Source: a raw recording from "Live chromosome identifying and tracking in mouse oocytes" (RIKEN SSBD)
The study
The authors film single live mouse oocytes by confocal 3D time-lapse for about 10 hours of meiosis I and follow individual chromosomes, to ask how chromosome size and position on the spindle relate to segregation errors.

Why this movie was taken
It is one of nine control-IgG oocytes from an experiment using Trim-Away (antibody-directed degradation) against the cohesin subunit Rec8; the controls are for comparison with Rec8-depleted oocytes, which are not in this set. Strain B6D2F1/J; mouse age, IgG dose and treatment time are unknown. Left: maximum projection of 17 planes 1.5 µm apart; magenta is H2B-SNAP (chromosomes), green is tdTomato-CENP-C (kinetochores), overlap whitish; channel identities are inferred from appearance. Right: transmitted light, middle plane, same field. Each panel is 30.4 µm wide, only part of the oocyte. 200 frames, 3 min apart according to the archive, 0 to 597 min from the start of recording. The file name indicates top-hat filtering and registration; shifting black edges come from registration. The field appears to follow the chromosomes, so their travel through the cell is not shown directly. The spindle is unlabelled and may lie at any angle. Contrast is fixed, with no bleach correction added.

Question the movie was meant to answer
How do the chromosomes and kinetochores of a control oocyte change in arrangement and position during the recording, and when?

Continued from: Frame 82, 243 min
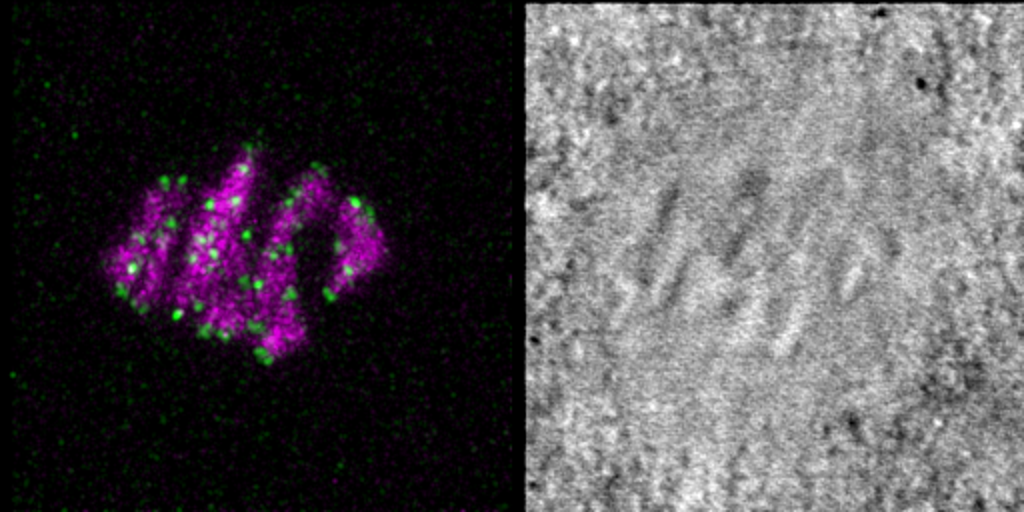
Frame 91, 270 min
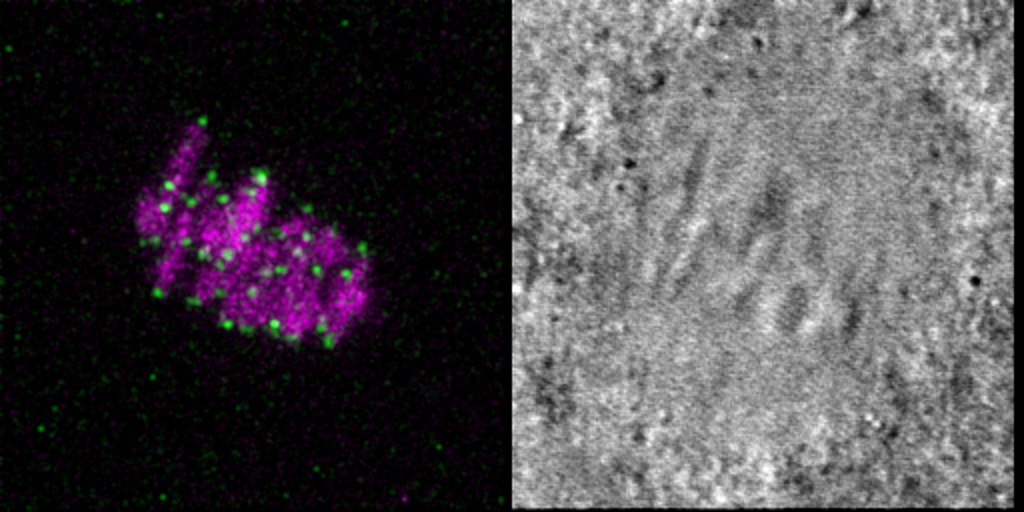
The oocyte is still in prometaphase, but its spindle has gathered most bivalents into a more compact band, while one bivalent strays toward a pole. The outer flank group first elongates, with CENP-C foci midway as well as at its ends by 252 min, suggesting bivalents in tandem. The gap beside it then shrinks from 258 min and is nearly closed by 264 min. In that half of the set, spread along the shared direction falls from about 11 to 7–8 µm. Congression is likely, although a belt turning edge-on would also hide its interior and look thinner.

On the opposite flank, a narrow rod projects by 264 min and by 270 min extends about 3 µm beyond its neighbours, with one focus at its tip and others near its base. It is probably one bivalent pulled poleward by unbalanced kinetochore forces; a similar displaced tip at 252 min had not persisted. Many foci remain inside the band, so two clean kinetochore rows have not formed, and homologs have not separated.

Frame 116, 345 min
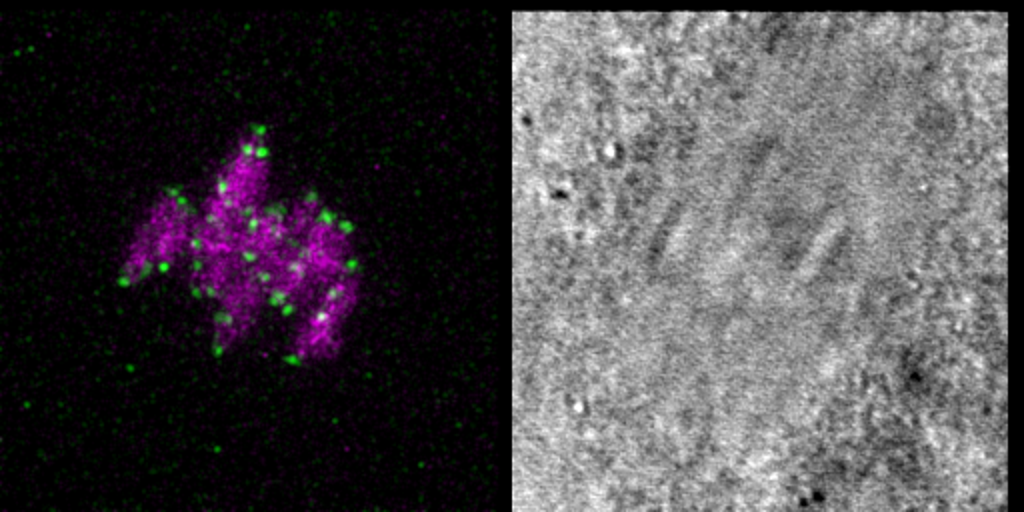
The oocyte is still in prometaphase, about 5.3 h after germinal vesicle breakdown, and its spindle has not held the bivalents on one plate. By 282 min the compact band has reopened into parallel columns with chromatin-poor gaps. Spread in the formerly compact half rises again from about 7 to 10 µm or more, so the 270 min compaction was temporary: either unstable congression or a belt seen edge-on.

The rod displaced toward one pole is largely retracted by 294 min. Toward the other pole, a compact body extends beyond the set by 282 min, merges in projection at 306 min, and projects again from 309 min. By 312 min, and again at 333 min, CENP-C marks both its ends, about 4.5 µm apart, suggesting one bivalent pulled off-centre yet attached toward both poles. At 345 min it lies closer along the flank.

Midway CENP-C foci at 333 min again indicate bivalents in tandem. By 345 min the central chromatin spans about 13 µm, with tips projecting toward both poles, probably separate bivalents sliding apart. Most CENP-C foci remain within the set, so this does not look like homolog separation.

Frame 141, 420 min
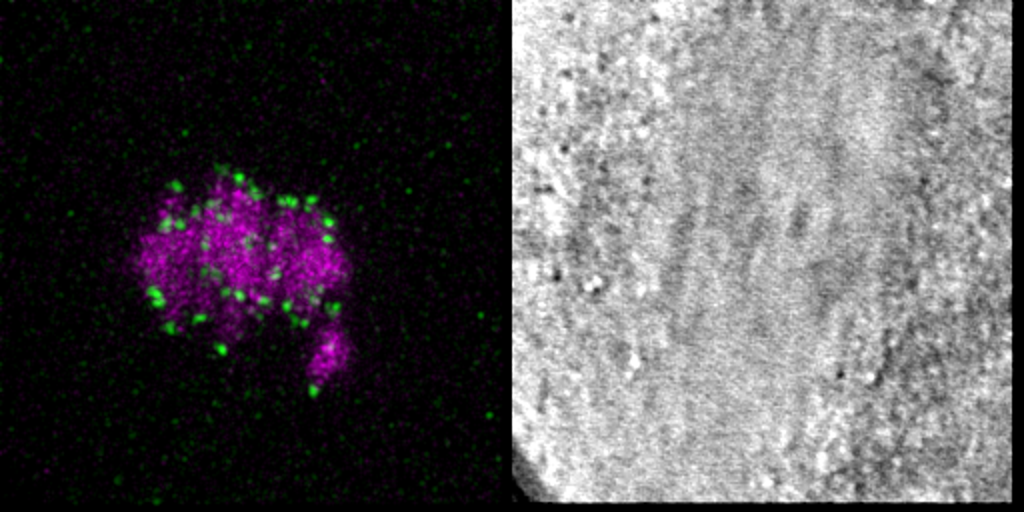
The oocyte is approaching metaphase: its spindle has gathered most bivalents into a compact band, but one bivalent-sized body still lags toward a pole. The detached flank group joins the set by 369 min, and recurring poleward tips are largely drawn in by 408–420 min, leaving a main band about 12–13 µm wide and 9–10 µm deep. CENP-C foci now concentrate along its two opposite faces, as expected if homologous kinetochores are mostly under opposing pulls. Some remain midway, so alignment is incomplete or viewed at a tilt.

The off-centre body projects at 357 min, partly merges at 369 min, then stays displaced from about 375 min, by varying amounts. By 420 min it is nearly detached, with a focus at its outer tip and others near its inner end, probably reflecting unequal kinetochore forces.

Chromosome columns and transmitted-light streaks turn together by about 20°, so the spindle or oocyte rotated. A dark curved corner boundary, probably the oocyte edge, appears by 408 min, hinting at movement toward the cortex. Homologs have not separated.

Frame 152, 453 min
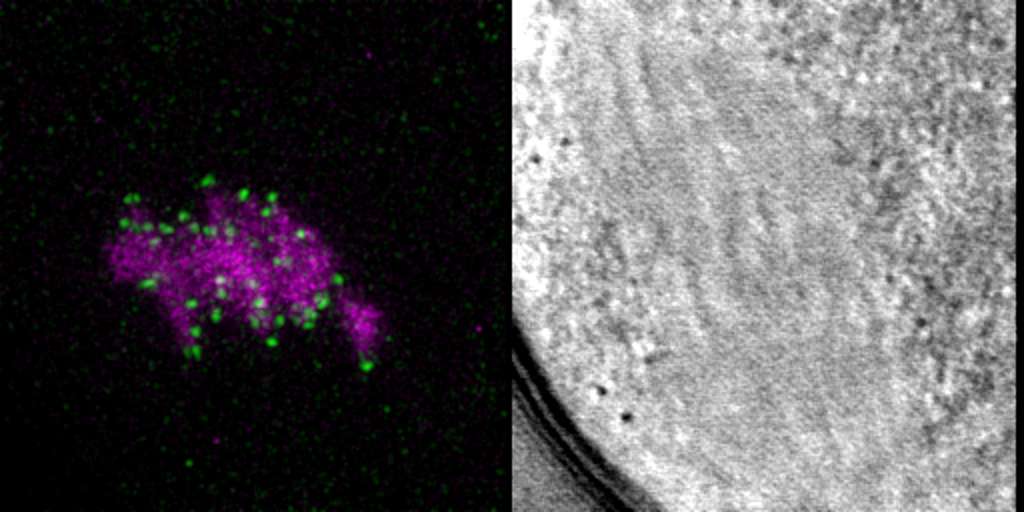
The oocyte is still in late prometaphase, about 7 h after germinal vesicle breakdown, and its spindle nearly completes alignment but does not hold it. The lagging bivalent shows CENP-C at both ends, about 5 µm apart, at 432–438 min, then slides inward along the flank. By 447 min it lies almost level with the set, whose foci line two faces. By 453 min it projects poleward again across a gap of about 1 µm, and a rod on the opposite flank extends toward the same pole. Unequal forces on homologous kinetochores are probably still being corrected; rotation in projection could exaggerate both shifts. Homologs have not separated.

Chromosome columns and transmitted-light streaks turn together by roughly 40°, bringing the presumed spindle axis nearly parallel to the nearby oocyte edge. The distance from chromosomes to that edge falls from about 19 to 15 µm, strengthening the case for movement toward the cortex, which actin drives in other mouse oocytes (PMC6168559), although a change in focal plane could contribute.

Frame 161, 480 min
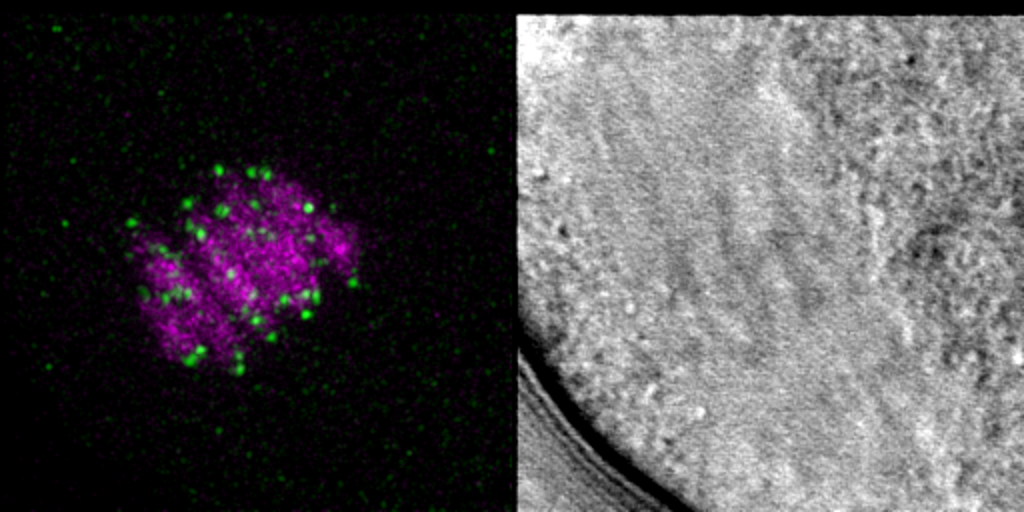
The oocyte is still in late prometaphase, nearing metaphase: its spindle draws the strays back so that all the chromatin again fits one band, about 13 µm wide and 9–10 µm deep. The lagging bivalent merges with its flank at 462 min, projects poleward at 468 min, then lies nearly level by 480 min, its outer focus still at the margin. On the opposite flank, chromatin reaches toward both poles at 462 min and is largely retracted by 480 min. These reversals fit kinetochore attachments still being corrected, although rotation contributes to the outlines. By 480 min many foci line the two faces, but the cortex-side flank keeps foci midway, consistent with bivalents in tandem or a tilted view. Homologs have not separated.

The transmitted-light streaks turn only about another 10°, keeping the presumed spindle axis nearly parallel to the oocyte edge. The chromosome band turns further, by about 35°, and so comes closer to perpendicular to that axis, as a plate should. The set's centre moves from about 15 to 13 µm from the edge by about 470 min, then holds there.

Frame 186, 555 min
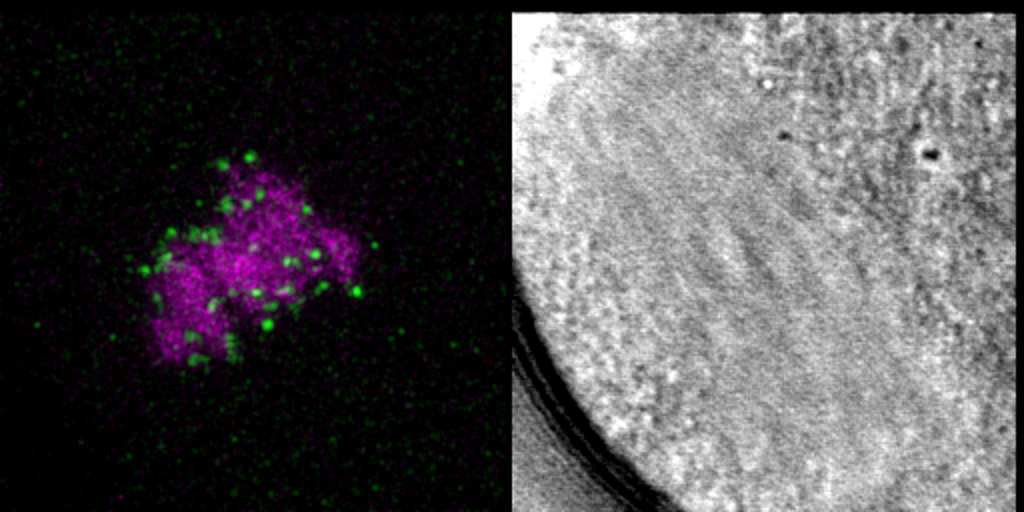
The oocyte reaches a metaphase-like arrangement but does not hold it: about 8.8 h after germinal vesicle breakdown, homologs are still together. By 492 min the band reopens along chromatin-poor gaps. At 504 min a rod on the cortex-side flank extends about 3 µm toward one pole with CENP-C at its tip; it is retracted by 516 min, while from 510 to 528 min a bivalent-like body on the opposite flank projects toward the same pole. Both flanks are drawn in by 531–543 min, leaving the tidiest band so far, about 13 µm wide and 8 µm deep, with most foci on its two faces. By 555 min the body on the flank away from the cortex projects again, a strong focus at its outer end.

Attachments are probably still being corrected there. Such misalignment might prolong checkpoint signalling, which is not measured here; in other mouse oocytes, a single bivalent sustained checkpoint delay in half-sized cells (PMC3220673), yet rare misaligned bivalents need not stop division (PMC3898714). The band also rocks by roughly 40° while the transmitted-light streaks stay within about 12°, so bivalents sliding along the spindle explain this better than the spindle turning. Its centre stays about 13 µm from the oocyte edge, so no further cortical approach is evident.

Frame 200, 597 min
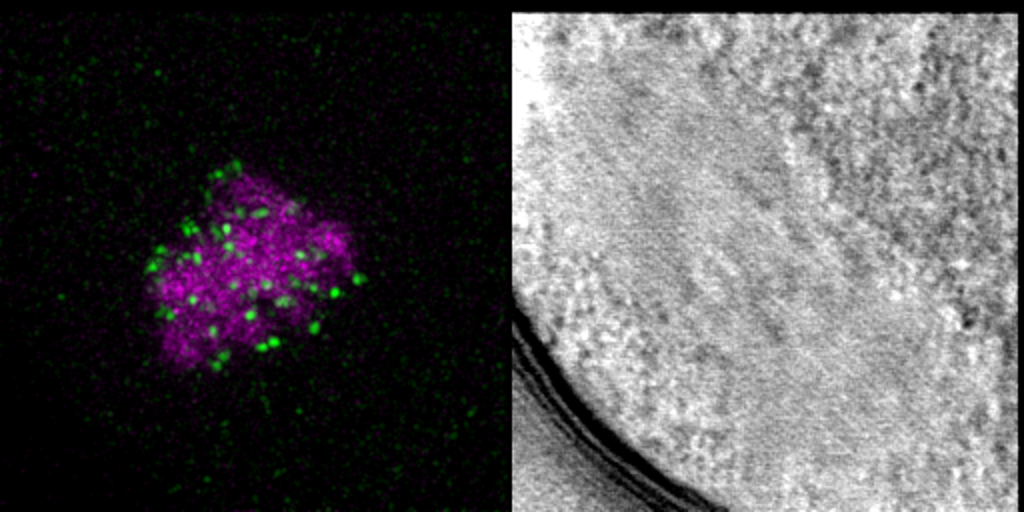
The oocyte ends the recording in a metaphase-like state, about 9.5 h after germinal vesicle breakdown, still aligning bivalents and with homologs together. Control over stray bivalents remains intermittent. A rod on the cortex-side flank extends toward one pole at 561 min and is drawn in by 570 min. The opposite flank's body nears the band, which by 582 min is about 13 µm wide and 8 µm deep, with most CENP-C foci on its two faces. At 588–594 min a rod on that flank extends up to about 3 µm toward the other pole, then retracts by 597 min. Kinetochore forces are probably still being balanced, although some foci seen midway may reflect tilt.

The granule-poor zone gains a sharper, straighter border away from the cortex, probably the spindle's edge excluding organelles, though focus could contribute. The set stays about 13 µm from the oocyte edge.

Intact bivalents suggest separase has not cleaved arm Rec8. Three other control-IgG oocytes of this experiment separate their homologs about 7–9 h after envelope breakdown, so this one is later than all three. A delay is likely, perhaps linked to its strays; the recording ends too soon to call it an arrest or to judge segregation.

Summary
In meiosis I, spindle microtubules pull the two homologs of each bivalent through opposing kinetochores, while crossovers and arm cohesin keep them joined. This oocyte began in prophase arrest, with centromeres probably clustered and many lying around the nucleolus. The germinal vesicle broke down and the nucleolus dissolved mostly between 24 and 30 min, and the chromatin around the nucleolus collapsed into a dense mass. CENP-C decorated the arms as the chromosomes condensed, peaking at 36–42 min, falling to about half by 54 min and declining slowly afterwards. From 48 to 81 min the bivalents separated into individual bodies in a shell-like group, and from about 126 min most shared one direction, probably because a bipolar spindle had formed. A long prometaphase followed, with bivalents straying and returning and a compaction at 270 min that did not last. A compact band formed by about 420 min and was tidiest at 531–543 min. Bivalents still strayed until the end, at 597 min, with homologs unseparated about 9.5 h after envelope breakdown.

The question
The movie answers this partly. It clearly shows the order of rearrangement: clustered foci in the nucleus (0 min), individual bivalents (72 min), parallel columns (192 min), incomplete alignment with poleward strays (345 min), and a band about 13 by 8–9 µm with most foci on two faces (582–597 min). Spread along the shared direction fell from about 16–18 µm at 147–168 min to about 8–10 µm late, with reversals. Tilt and projection blur alignment times, individual identities and kinetochore counts; stable biorientation is not shown. Anaphase lies outside the recording, so segregation errors cannot be judged. Three other control-IgG oocytes separated homologs about 7–9 h after breakdown, so this cell is slow among the four compared and should not stand alone as the baseline for Rec8 loss.

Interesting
1. CENP-C transiently coated chromosome arms just after envelope breakdown, then fell while H2B stayed bright. The same rise and fall, peaking about 10–15 min after breakdown, occurs in three other control oocytes, so it is reproducible in this experiment. Excess cytoplasmic tdTomato-CENP-C may bind chromatin until phosphorylation or centromere loading removes it. I am sure of the event, unsure of the cause. Test: compare endogenous CENP-C and several expression levels, and use FRAP.

2. A bivalent-sized body on one flank repeatedly left and rejoined the set (about 282–555 min), often with CENP-C at both ends. One bivalent may keep correcting its attachments and may delay anaphase in this late oocyte, but identity across mergers is uncertain, and it is debated how well one misaligned bivalent holds the checkpoint (PMC3220673, PMC3898714). Test: track it in 3D with a chromosome-specific label, measure checkpoint proteins, and perturb Aurora B/C.

3. The set came within about 13 µm of the oocyte edge by about 470 min, then stopped approaching, its presumed axis nearly parallel to that edge. This need not be stalled migration: two other controls lay about 12–13 µm from the edge just before anaphase and separated their homologs roughly parallel to it. Elsewhere, most mouse oocytes began anaphase with the spindle perpendicular to the cortex, and a further actin-driven migration followed anaphase onset (PMC6168559). Confidence is low without a spindle label. Test: image tubulin and actin in whole oocytes through polar body extrusion.

